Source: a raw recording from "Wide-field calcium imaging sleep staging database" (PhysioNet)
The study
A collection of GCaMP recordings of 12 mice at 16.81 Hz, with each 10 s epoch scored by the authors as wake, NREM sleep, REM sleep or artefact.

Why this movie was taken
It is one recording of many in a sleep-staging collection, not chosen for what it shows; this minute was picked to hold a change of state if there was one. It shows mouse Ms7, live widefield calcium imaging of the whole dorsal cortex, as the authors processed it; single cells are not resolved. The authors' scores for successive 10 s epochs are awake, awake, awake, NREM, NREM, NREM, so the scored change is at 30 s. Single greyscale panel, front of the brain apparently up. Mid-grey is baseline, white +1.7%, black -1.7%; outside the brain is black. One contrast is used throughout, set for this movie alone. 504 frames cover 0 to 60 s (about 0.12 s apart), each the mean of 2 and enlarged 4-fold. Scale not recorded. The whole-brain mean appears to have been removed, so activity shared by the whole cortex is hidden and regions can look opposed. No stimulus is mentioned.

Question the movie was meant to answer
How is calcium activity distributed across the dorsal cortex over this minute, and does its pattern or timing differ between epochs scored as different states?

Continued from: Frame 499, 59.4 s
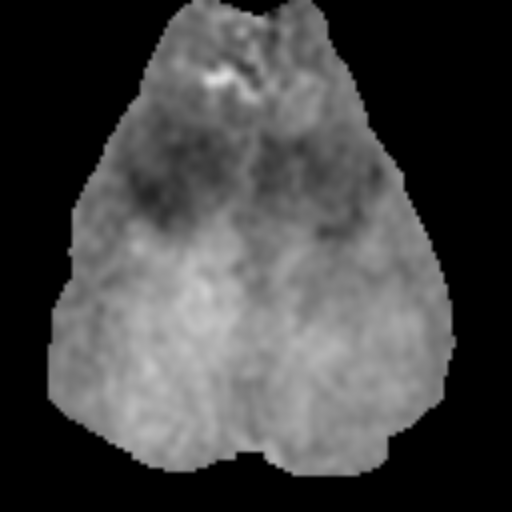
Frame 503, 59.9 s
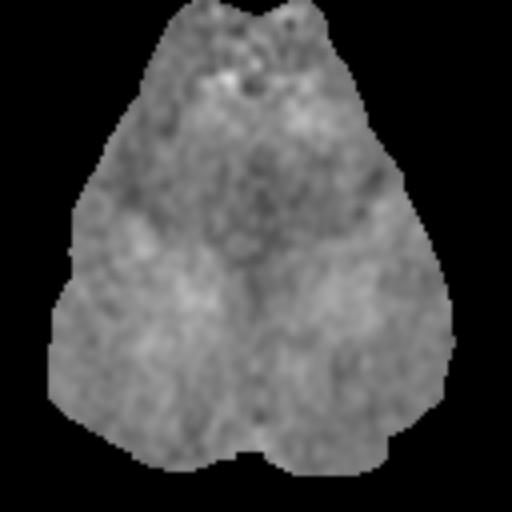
The sleeping cortex ends its frontal quiet phase within about half a second, probably as motor networks resume firing from the front while the remaining low contracts backward and toward the midline. The paired motor lows, deep at 59.4 s, weaken and reach the retrosplenial midline by 59.5 s. By 59.6 s they are shallow and mostly medial, and by 59.9 s the most anterior motor cortex is mildly high on both sides.

The active rear subsides unevenly: visual cortex falls to baseline or slightly below by 59.8 s, while paired medial parietal-somatosensory highs linger, stronger in one hemisphere. Mean removal couples this fall to frontal recovery.

This order again suits backward travel of a NREM slow wave, but unlike at 54.6 s the low fades before taking over parietal cortex, so waves probably differ in how far they spread. The narrow retrosplenial low could be partly sinus signal, and the junction's shifting bright and dark spots still suggest local blood volume or displacement.

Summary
Dorsal cortical networks exchange excitation through corticocortical, callosal and thalamic connections, and GCaMP reports their pooled calcium. During scored wake (0 to 30 s), mouse Ms7's cortex showed mostly weak, changing regional differences, broken by a one-sided parietal activation at 1.6 s, two bilateral motor pulses at 12 to 14.8 s, and a parietal-low to parietal-high reversal within about 0.6 s at 20.3 to 20.9 s. A strong asymmetric parietal low at 23.9 s coincided with a bright venous sinus. Motor cortex gave way to parietal and visual cortex at 29.1 to 29.3 s, just before the scored change, and more weakly at 33.4 to 33.6 s.

In scored NREM, frontal-motor cortex repeatedly fell below average while parietal and, in the later bouts, visual cortex rose (36, 38.3 to 39.4, 41.3, 43.5 to 45.8, 50.8, 51.7 to 52.7, 54.0 and 58.8 to 59.4 s). Lows moved backward near the midline at 42.2 to 43.2 s, reached parietal cortex at 54.6 s, and contracted backward at 59.4 to 59.9 s, whereas the strongest bout began in visual cortex at 51.7 s. This probably reflects NREM slow waves, with networks falling silent and resuming at different times.

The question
The movie answers partly. Activity is distributed as broad, largely bilateral patches, opposing frontal-motor to parietal and posterior cortex. The size of front-rear swings rises gradually: their standard deviation in successive 10 s epochs is 0.24, 0.29, 0.41, 0.38, 0.57 and 0.69%. The first NREM epoch therefore resembles the last wake epoch, and the clear increase comes after 40 s. On average the front also sits lower relative to the rear in NREM than in wake. Timing is irregular, with returns 0.6 to 1 s apart only around 43.5 to 45.8 s. Front and rear mostly oppose with no delay; a weak tendency for parietal cortex to follow medial motor cortex by about 0.7 to 0.8 s is similar in wake and NREM.

Mean removal hides cortex-wide slow waves and exaggerates opposition. In another recording of this mouse, scored wake has swings as large as NREM here (0.56 to 0.58%). This is one transition without EEG, muscle or behavioural signals, so I cannot stage sleep from it or attribute the difference to state.

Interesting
First, fast front-rear reversals occur at 20.3 to 20.9 and 29.1 to 29.3 s, before the scored change, as well as at 33.4 to 33.6 s. Slow waves also occur in resting wakefulness (PMC5401891), or 10 s scoring may blur the transition. Confidence is low to moderate; aligning many transitions to EEG, muscle tone and pupil size, with the whole-brain mean restored, would test this.

Second, local networks can act alone. Medial motor cortex stays high at 41.3 s but joins the frontal low at 50.8 s, and nearly the same one-sided parietal patch activates at 1.6 s in wake and 58.7 s in NREM. I am moderately sure of the pattern, less of its cause; regional electrodes would test it.

Third, the sinus is bright at 23.9 s, dark at 33.6 s, and often differs from its frontal junction. Subtracting shared activity could alter unlabelled vessels, but opposite junction arms imply local blood volume or displacement, and blood volume does rise over about 30 s as mice enter NREM in other work (PMC7758068). I am fairly sure of a mixed vascular signal, unsure of the proportions; haemoglobin-sensitive reflectance, motion tracking and unsubtracted data would separate them.

